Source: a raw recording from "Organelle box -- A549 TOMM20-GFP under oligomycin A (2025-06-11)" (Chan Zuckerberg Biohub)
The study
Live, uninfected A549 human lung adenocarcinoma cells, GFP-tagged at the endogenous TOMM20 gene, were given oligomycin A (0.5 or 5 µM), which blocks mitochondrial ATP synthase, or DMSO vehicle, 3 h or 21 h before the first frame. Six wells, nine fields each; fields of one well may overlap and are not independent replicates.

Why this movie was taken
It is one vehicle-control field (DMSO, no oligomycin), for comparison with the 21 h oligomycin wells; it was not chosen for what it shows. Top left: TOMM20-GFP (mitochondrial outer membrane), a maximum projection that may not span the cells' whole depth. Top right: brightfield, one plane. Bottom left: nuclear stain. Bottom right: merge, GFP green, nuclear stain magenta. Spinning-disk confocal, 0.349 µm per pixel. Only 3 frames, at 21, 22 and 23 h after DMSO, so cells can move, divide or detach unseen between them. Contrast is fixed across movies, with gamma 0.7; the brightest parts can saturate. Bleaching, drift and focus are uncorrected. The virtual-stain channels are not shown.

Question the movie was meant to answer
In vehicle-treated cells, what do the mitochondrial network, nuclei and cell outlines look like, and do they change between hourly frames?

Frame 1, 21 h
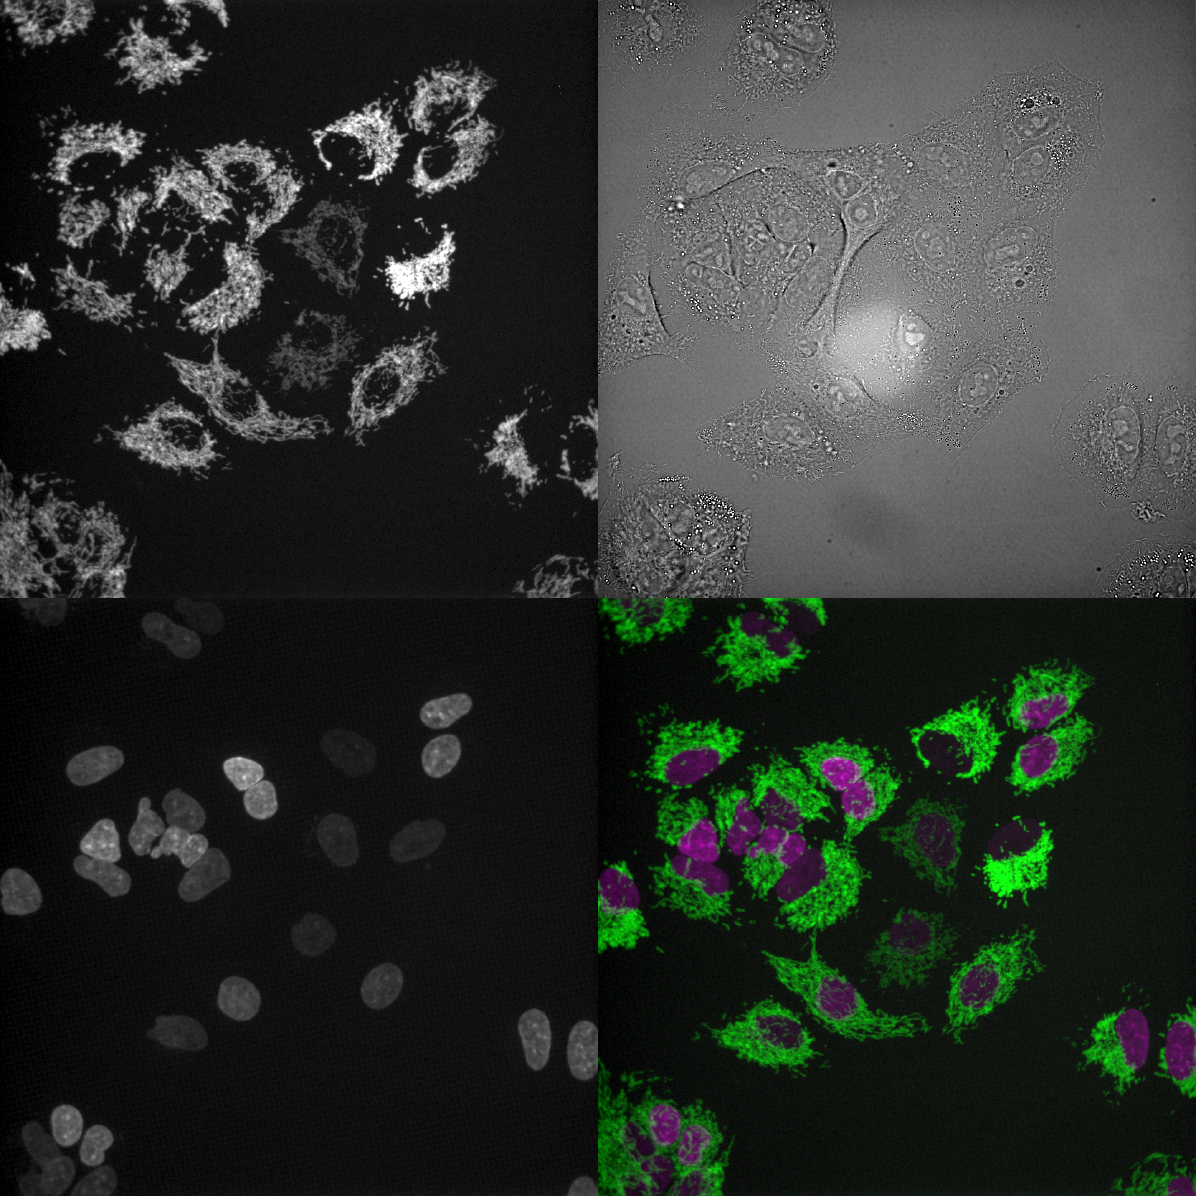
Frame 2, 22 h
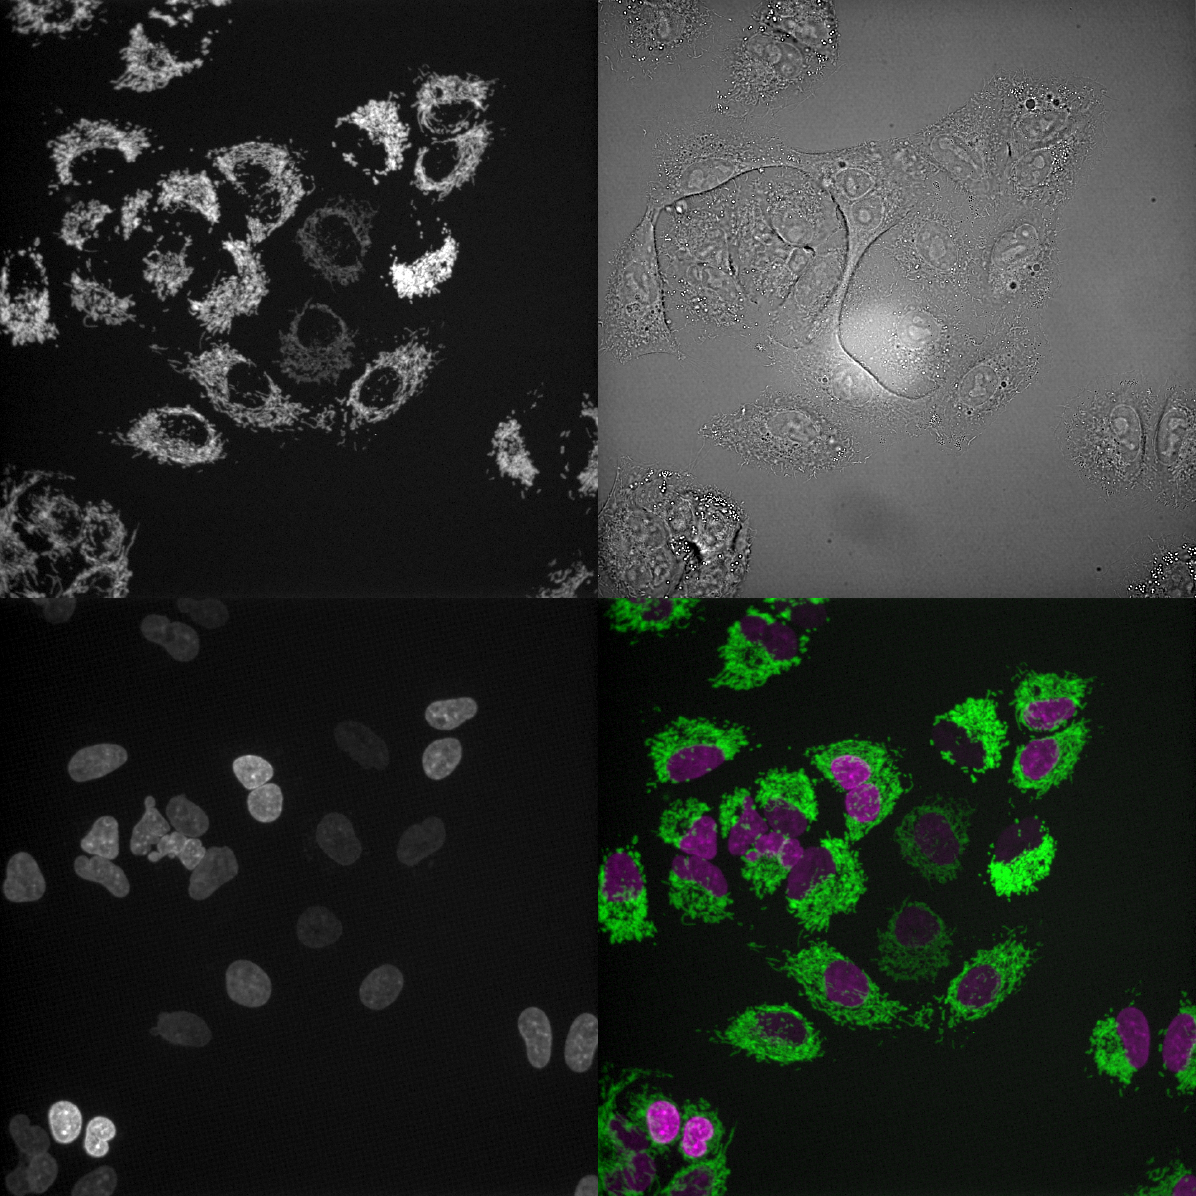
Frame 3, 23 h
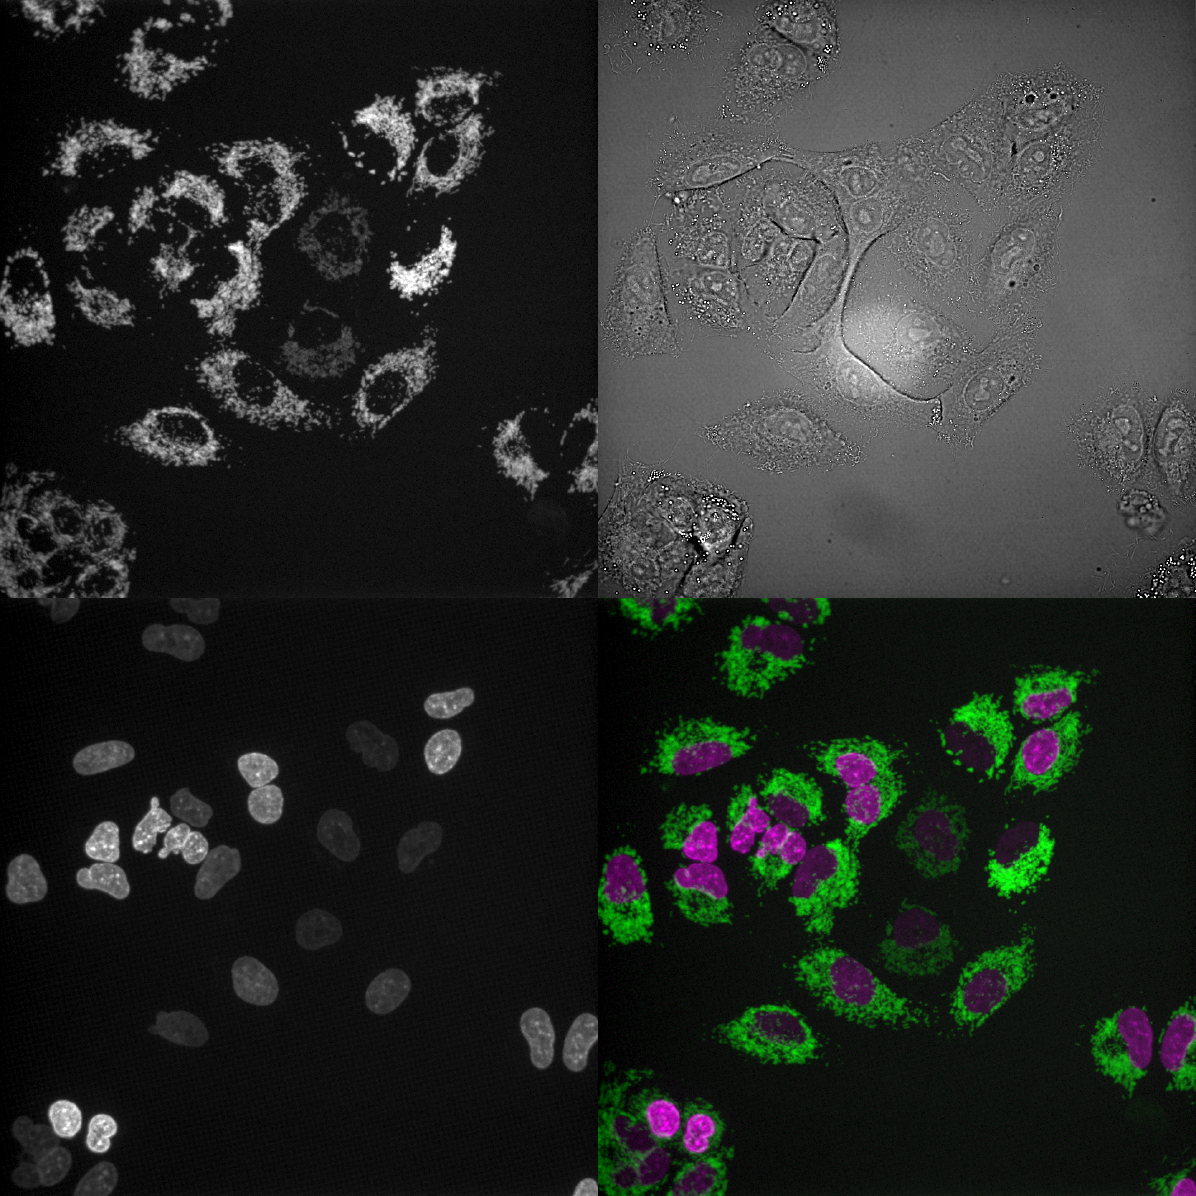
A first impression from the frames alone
Mitochondrial shortening and nuclear stain gain are separable responses. Seen: well-spread single cells change from threads to short rods and dots by 23 h with little change in nuclear stain. In the lower-left cluster, two nuclei are already bright at 22 h while thread-like mitochondria remain visible around them. Inference: if one injury drove both in sequence, the same cells should show both in a fixed order. The mismatch suggests two thresholds or two causes, for example light or metabolic stress on mitochondria field-wide and contact- or thickness-dependent dye handling in crowded cells. Overlap in the cluster limits assigning mitochondria to individual nuclei.

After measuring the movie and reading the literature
Mitochondria shorten whether or not nuclei brighten
In one film of untreated lung cancer cells, mitochondria looked shorter after two hours in 10 of 10 cells whose nuclear dye stayed flat and in 5 of 5 cells whose dye rose strongly, so shorter mitochondria do not require dye gain, but the film cannot say whether the two changes have separate causes.

Tests this claim needs and does not have come first. No GFP-only, dye-only or dark control exists here, so cause is untested. The proposed refuting test, a per-cell correlation between shortening and stain gain, was run but is uninformative: the automated measure disagrees with itself when each cell is split in half (rho 0.08).

What is seen. In the five named spread cells, mitochondria change from threads to short pieces between 21 and 23 h while nuclear stain stays flat (5 of 5). In the lower-left cluster, two nuclei gain 2.4 to 3.0 fold mean stain by 22 h, with threads still visible nearby. Both halves of the observation exist. The mismatch, however, is one-sided. I scored 21 and 23 h crops with the nucleus hidden and the frame order hidden: 33 of 42 cells looked shorter later, none earlier, and 9 were ties. In the main movie this included 10 of 10 flat cells and 5 of 5 strong stain gainers, the cluster pair among them. Thus shortening does not need stain gain, but strong stain gain without shortening was not found here by 23 h.

Timing is mixed. Of the five strong gainers, two shortened before stain rose, one had both by 22 h, one gained stain first, and one was unclear. Five cells and hourly frames cannot settle order.

Against this reading, automated free ends rose in 7 of 10 flat cells and 0 of 5 gainers in the main movie (p = 0.026, uncorrected), though this did not repeat elsewhere (19 of 36 v 8 of 12, p = 0.51). In a less strict scoring, 3 of 13 gainers in other fields looked unshortened. The link to crowding holds in this field (0.66) but not in the other three (0.045).

Could the images have produced it? A maximum projection that may miss depth can hide threads in thick cells, and this plausibly affects the gainers. Nuclear depth coverage is unstated. Dimming and blur do not reproduce the rise in ends, and sham pairs were all called ties (13 of 13), though they were recognisable. Three excerpted hourly frames hide the events between.

I favour one imaging or culture stress with cell-specific dye handling (about 55 %, inferred); two separate causes (25 %) and a resolution limit (20 %) remain. The nearest opened paper, PMC5113006, shows A549 cells differ in Hoechst efflux but follows neither single nuclei over time nor mitochondria. What is left as new is the pairing in one vehicle well, a caution that these controls change over two hours.

Deciding experiment: each light alone, a dark arm, an efflux inhibitor, and frames every few minutes.

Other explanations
1. Two separate causes or thresholds, the first reader's view (about 25 %). For: variable order in 5 gainers, flat stain in 10 of 10 shortened cells, 0 of 5 v 7 of 10 by automated ends. Against: 5 of 5 gainers also shorten by order-hidden scoring, and one stress with two sensitivities predicts the same. 'Two thresholds' of one stress is hardly distinct from my explanation; untested.
2. The apparent mismatch in gainers is a resolution limit of dense, overlapping mitochondria (about 20 %). For: automated ends show no rise in gainers that look shortened; end change falls with starting density (rho -0.45) and crowding (-0.34). Against: it cannot remove the clear isolated cells.
3. Bleaching or defocus only: disfavoured, not excluded, because simulated blur is not a real focal shift.
4. Nuclear condensation or focus only for the pair: disfavoured, integrated stain rises 2.6-2.9 fold with area -8 %, and the nearest tracked cluster nucleus stays at log2 -0.00; nuclear z-coverage is not stated. In wells with retraction, stain gain does track nuclear shrinkage (rho -0.63, -0.80).
5. Crowding drives stain gain: 1 main-field association (0.66), absent in 64 other DMSO cells (0.045).

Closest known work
Nearest, PMC5113006 (opened): A549 cells vary in Hoechst staining through ABCG2 efflux (18-20 % side population, dynamic, not clonal). Same line and dye-handling variability. Differs: flow cytometry, no per-nucleus gain over time, no mitochondria; and this record does not name its dye.
PMC11853634 (opened): laser excitation of red mitochondrial dyes alters mitochondrial shape in fibroblasts. Same concern; different dye, cell and shape.
PMC11468280 (opened): live Hoechst use limits proliferation at 57 nM; no mitochondria.
PMC6277708 and PMC7948979 (abstracts only): blue light and fission in retinal neuronal cells; calcium-driven Hoechst 33258 uptake in cervical cells.
Left as new: only the per-cell pairing of the two changes in a vehicle control. I did not find it in a short search.

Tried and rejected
- Per-cell correlation, the proposed refuting test: main rho -0.44 (-0.76 to 0.03), adjusted -0.09; 21 h DMSO pooled -0.32, adjusted -0.22. Rejected as a test, split-half reliability about zero.
- Line-coherence metric: equally unreliable, about half of cells shortened.
- Lagged correlations: none significant, uninformative.
- Object-size metric: mimicked by blur.
- First visual scoring: nucleus hidden but frame order known, so biased towards shortening; its 14 of 14 and 10 of 13 carry less weight than the order-hidden scoring. Agreement with automated change weak (0.19 to 0.30).
- Order-hidden scoring: single scorer who had already seen the main movie; some cells recognisable.
- A folder 'other5' was on disk unopened by me; not used.

